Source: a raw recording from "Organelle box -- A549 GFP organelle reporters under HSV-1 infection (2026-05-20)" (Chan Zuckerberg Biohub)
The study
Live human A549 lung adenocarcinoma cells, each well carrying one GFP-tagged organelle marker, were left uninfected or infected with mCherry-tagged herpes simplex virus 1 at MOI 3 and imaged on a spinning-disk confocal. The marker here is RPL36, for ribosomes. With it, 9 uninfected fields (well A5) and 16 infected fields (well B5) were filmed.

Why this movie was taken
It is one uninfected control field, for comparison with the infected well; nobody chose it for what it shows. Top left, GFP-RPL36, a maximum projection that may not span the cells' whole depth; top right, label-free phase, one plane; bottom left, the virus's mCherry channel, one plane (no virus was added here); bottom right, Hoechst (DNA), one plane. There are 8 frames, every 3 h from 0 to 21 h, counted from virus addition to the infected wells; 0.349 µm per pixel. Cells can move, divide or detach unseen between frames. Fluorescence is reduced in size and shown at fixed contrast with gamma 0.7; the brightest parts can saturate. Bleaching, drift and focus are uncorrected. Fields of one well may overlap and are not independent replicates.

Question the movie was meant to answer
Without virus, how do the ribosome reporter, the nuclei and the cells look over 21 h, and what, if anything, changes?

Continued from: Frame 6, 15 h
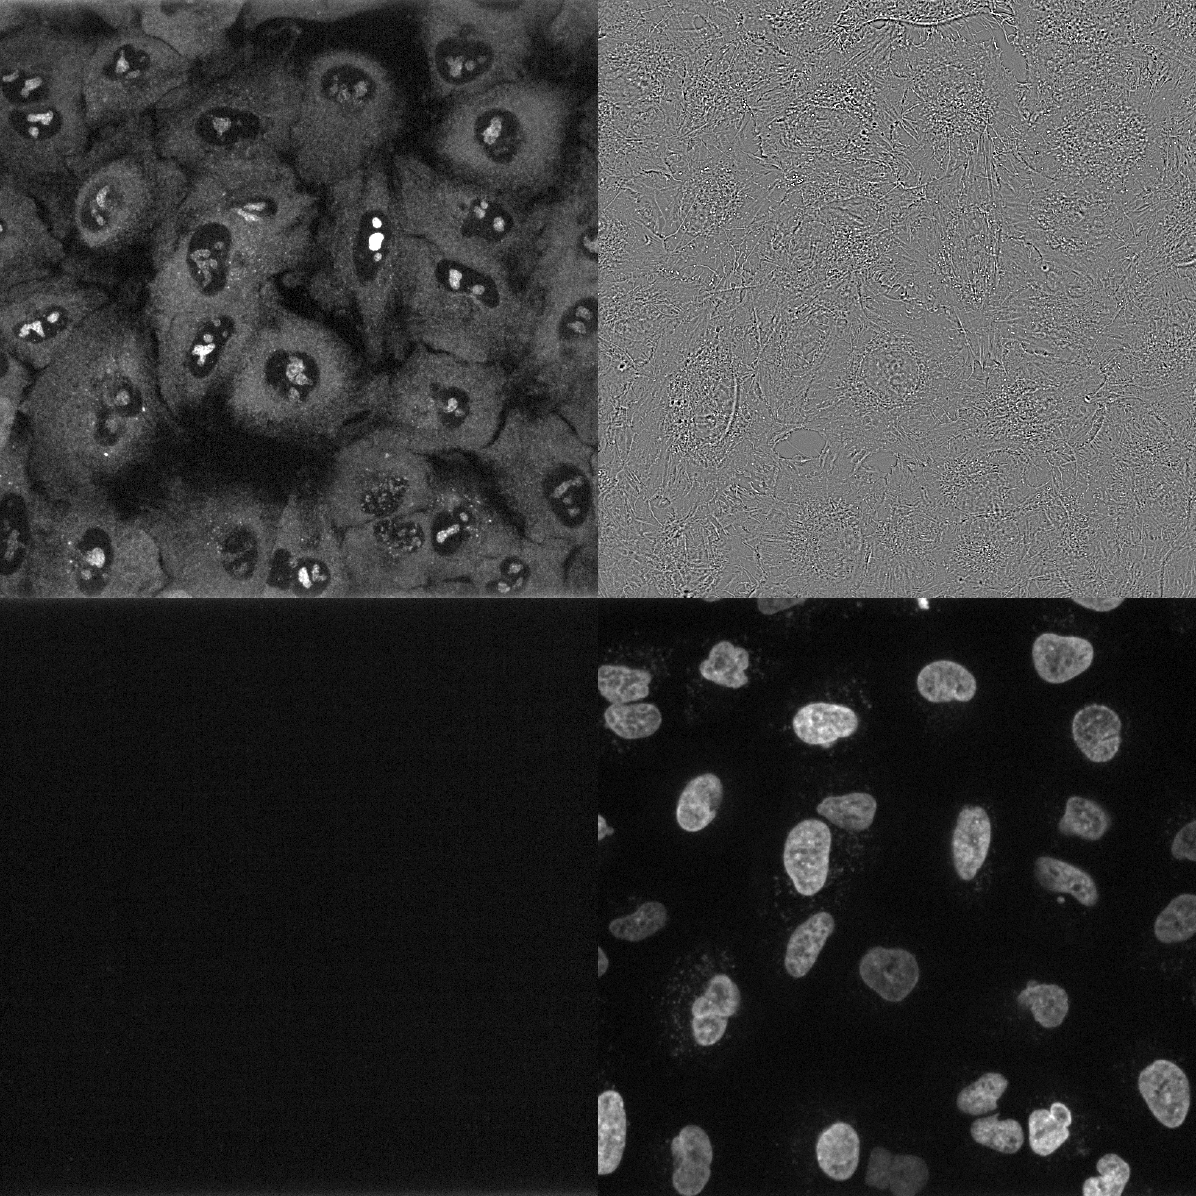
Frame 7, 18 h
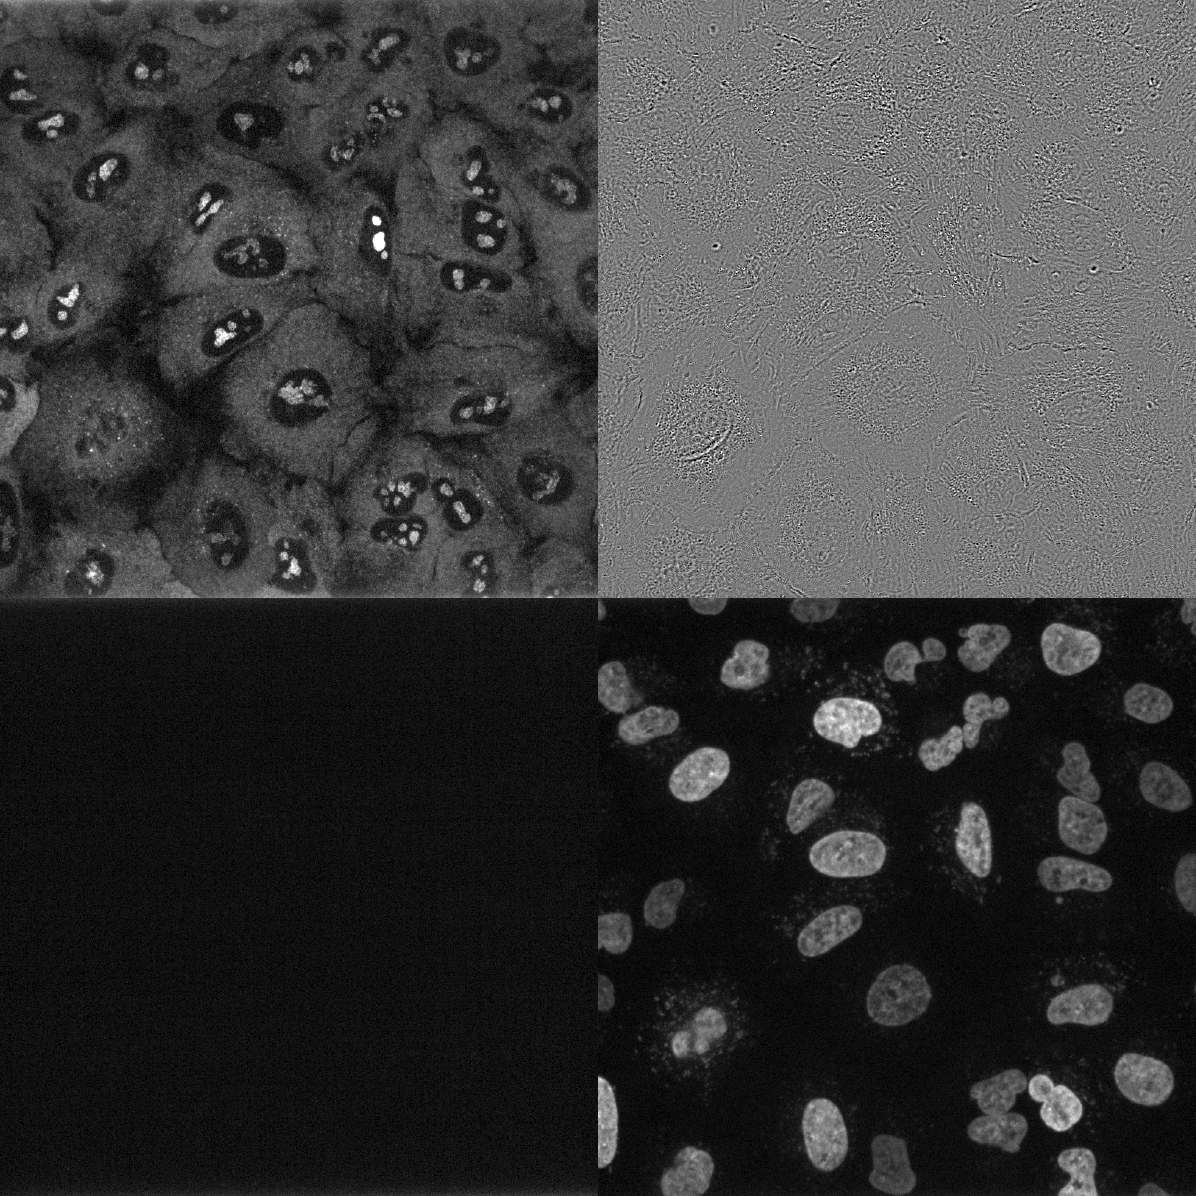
Two more divisions have probably finished, so this uninfected population keeps proliferating. Near the upper edge, two lobed nuclei lie close to where the cut-off bright DNA mass was, which favours mitosis over death. Just below, another close, lobed pair probably replaces a single interphase nucleus. Both pairs have decondensed chromatin and nucleolar GFP-RPL36, but the lower pair holds several separate nucleolar bodies per nucleus where the upper has one large cluster, so it may have left mitosis later. More nuclei have also appeared at the right, but migration obscures their parentage.

The lower-right daughters now have fewer, more compact foci, about twice as bright as at 15 h. This supports nucleolar fusion and resumed ribosome assembly as they advance into interphase.

The micronucleus persists beside its presumed parent. The nearly pinched-off lobe is rounder and contains GFP-RPL36 foci, but still touches its nucleus. The left-hand lobed cell looks thicker in phase but stays broadly spread, with a blurred nucleus and dim nucleoli; stress is possible, though focus contributes. Hoechst puncta outside nuclei have increased across the field, most clearly around the compact, bright nucleus. GFP-rich cell bodies now extend over the thinly covered lower gap; the virus channel remains at background.

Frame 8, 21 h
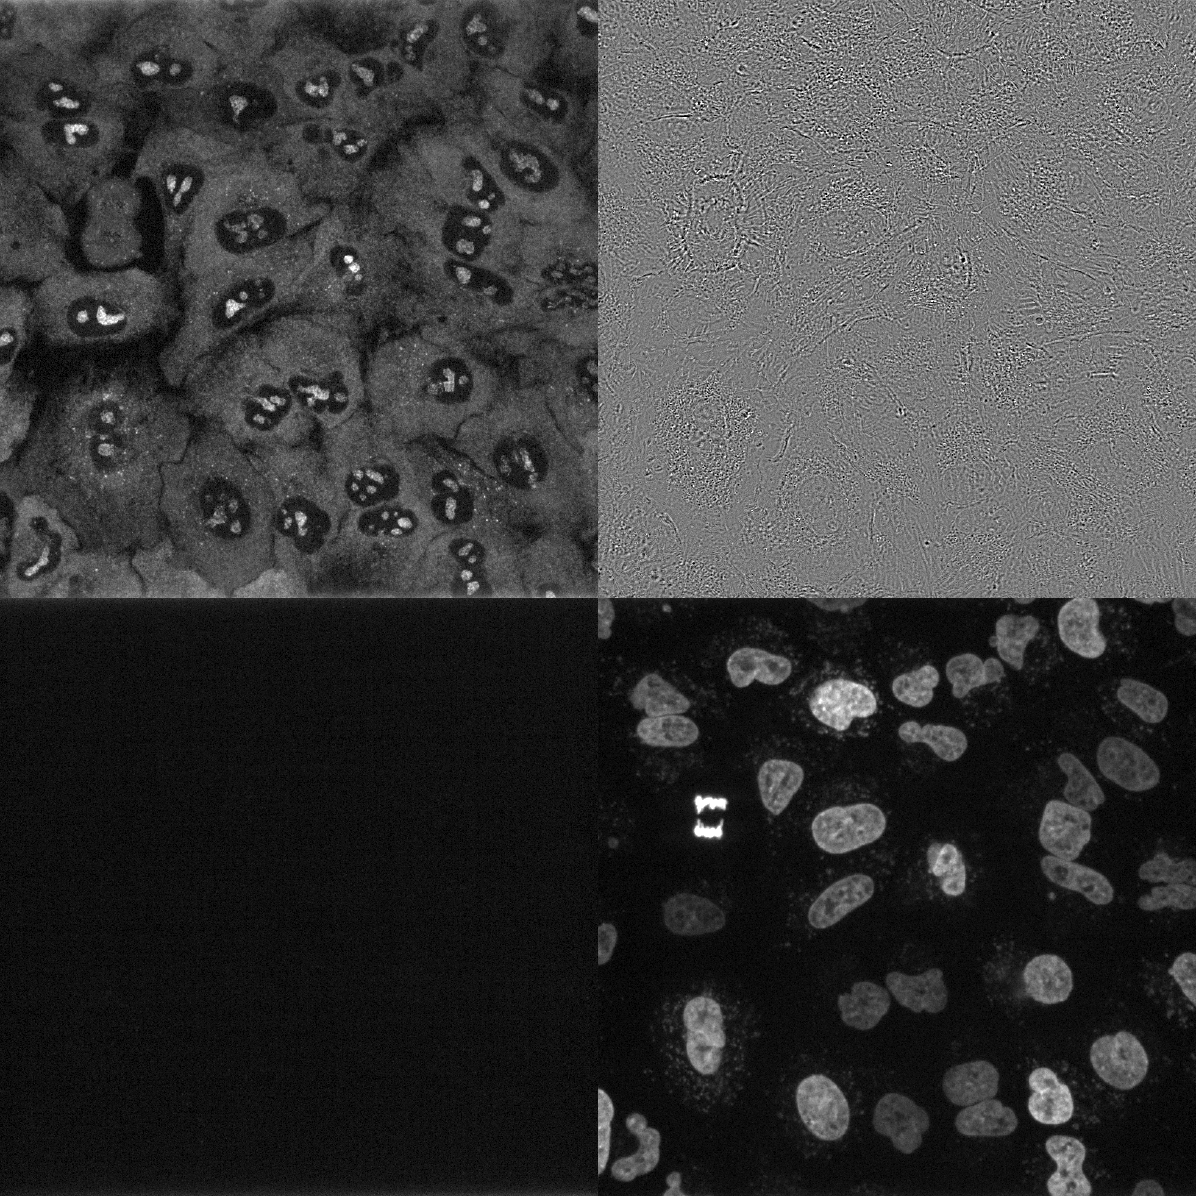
The population is still dividing at 21 h, and one cell is caught in anaphase. At the left, near the site of a large, bright interphase nucleus at 18 h, two parallel chromosome plates lie about 10 µm apart inside a rounded cell. Fine DNA projections at the plate edges point toward each other but do not meet in this plane, which fits trailing chromosome arms; no chromatin bridge is seen. Its GFP-RPL36 is diffuse without nucleoli, and its margins have withdrawn from its neighbours.

The large central nucleus has been replaced by two nucleolated nuclei, probably its daughters. At the right edge, two lobed nuclei with many small GFP-RPL36 foci have probably just left mitosis, repeating the early nucleolar rebuilding seen at 15 h.

The left-hand lobed cell is spread, with clearer nucleoli, weakening my stress reading. The nearly pinched-off lobe is broadly joined again, so it was not becoming a micronucleus; the presumed micronucleus nearby persists. The narrowed nucleus, whose nucleoli were the brightest at 18 h, is now small and folded, perhaps from squeezing or stress. The compact, bright nucleus of 9 h has since doubled in area, but its nucleolus still holds only about a quarter of its 6 h GFP-RPL36.

Without virus, nucleolar and cytoplasmic RPL36 persists in interphase cells, and the virus channel stays at background.

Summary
RPL36 is imported into the nucleus, joins pre-60S particles in nucleoli and returns to the cytoplasm in ribosomes. GFP-RPL36 kept that two-compartment pattern in interphase cells throughout. Subconfluent A549 cells at 0 h migrated and spread: bare substrate fell from about 24% of the field to 5% at 6 h and 1% at 9 h, when thin lamellae covered the large gap. Nuclei in the field rose from about 17 to 31 at 12 h and 44 at 21 h, through division and probably net immigration too, since other uninfected fields rose only about 1.5- to 1.9-fold. Chromosomes were caught segregating at 9 h and 21 h, and the compact DNA pair at 0 h was probably also late mitosis. GFP-RPL36 was diffuse, without nucleoli, in the cells dividing at 9 and 21 h. New pairs of nuclei at 3, 12, 15, 18 and 21 h imply further divisions, though 3 h gaps make parentage inferred. At 15 h new daughters held many small nucleolar foci, then fewer, brighter ones by 18 h, so ribosome assembly had probably restarted. Interphase nuclei changed shape as cells moved and crowded; the large lobed cell showed no division.

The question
Partly answered. Without virus, most interphase nuclei keep GFP-RPL36-rich nucleoli, sparse nucleoplasm and diffuse cytoplasmic signal in all eight frames; mitosis temporarily removes this pattern (9 and 21 h). One interphase nucleus is an exception: it lost about nine tenths of its nucleolar signal between 6 and 9 h and had regained only about a quarter of the 6 h level by 21 h, for unknown reasons. Cells proliferate and crowd (0 against 12 and 21 h), many nuclei are lobed from the start, and the virus channel stays at background. I saw no clear cell death. Cytoplasmic GFP around nuclei falls by about a quarter between 0 and 9 h, then levels off; three other uninfected fields of the well show a similar early fall. Spreading, focus, bleaching and real loss of reporter cannot be separated. The movie does not measure ribosome number or translation. One field of one well, without infected cells, cannot show variability or any viral effect.

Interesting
1. Chromosomes may missegregate without virus: a DNA thread joined the 9 h masses, and a small DNA body, faint at 12 h and clear from 15 h, sat beside a presumed daughter of the budded nucleus. The 21 h anaphase had trailing projections but no bridge in that plane. In HeLa cells under replication stress, micronuclei arise from bridges or lagging chromatids and can last a cell cycle [PMC2851613]. A related DNA dye, SiR-Hoechst, causes light-dependent anaphase bridges [PMC10509460], so this could be baseline instability or dye and light damage. Confidence is moderate. Test with minute-scale H2B imaging, lamin and centromere staining, and Hoechst-free controls.

2. Hoechst puncta outside nuclei increase, first mostly around a few cells including the lobed one, then across the field, roughly threefold per nucleus by 21 h. Three other uninfected fields show a similar rise. They could be dye in lysosomes, mitochondrial DNA or mycoplasma. The increase is fairly sure, its identity unknown. Test with LysoTracker, a mitochondrial DNA marker and mycoplasma PCR.

3. Daughters' small nucleolar foci consolidated and about doubled in brightness within 3 h (15 to 18 h), and similar foci reappeared in another pair at 21 h. Coalescence is likely, but fusion was not seen directly. Test with fibrillarin imaging every few minutes, with and without RNA polymerase I inhibition.

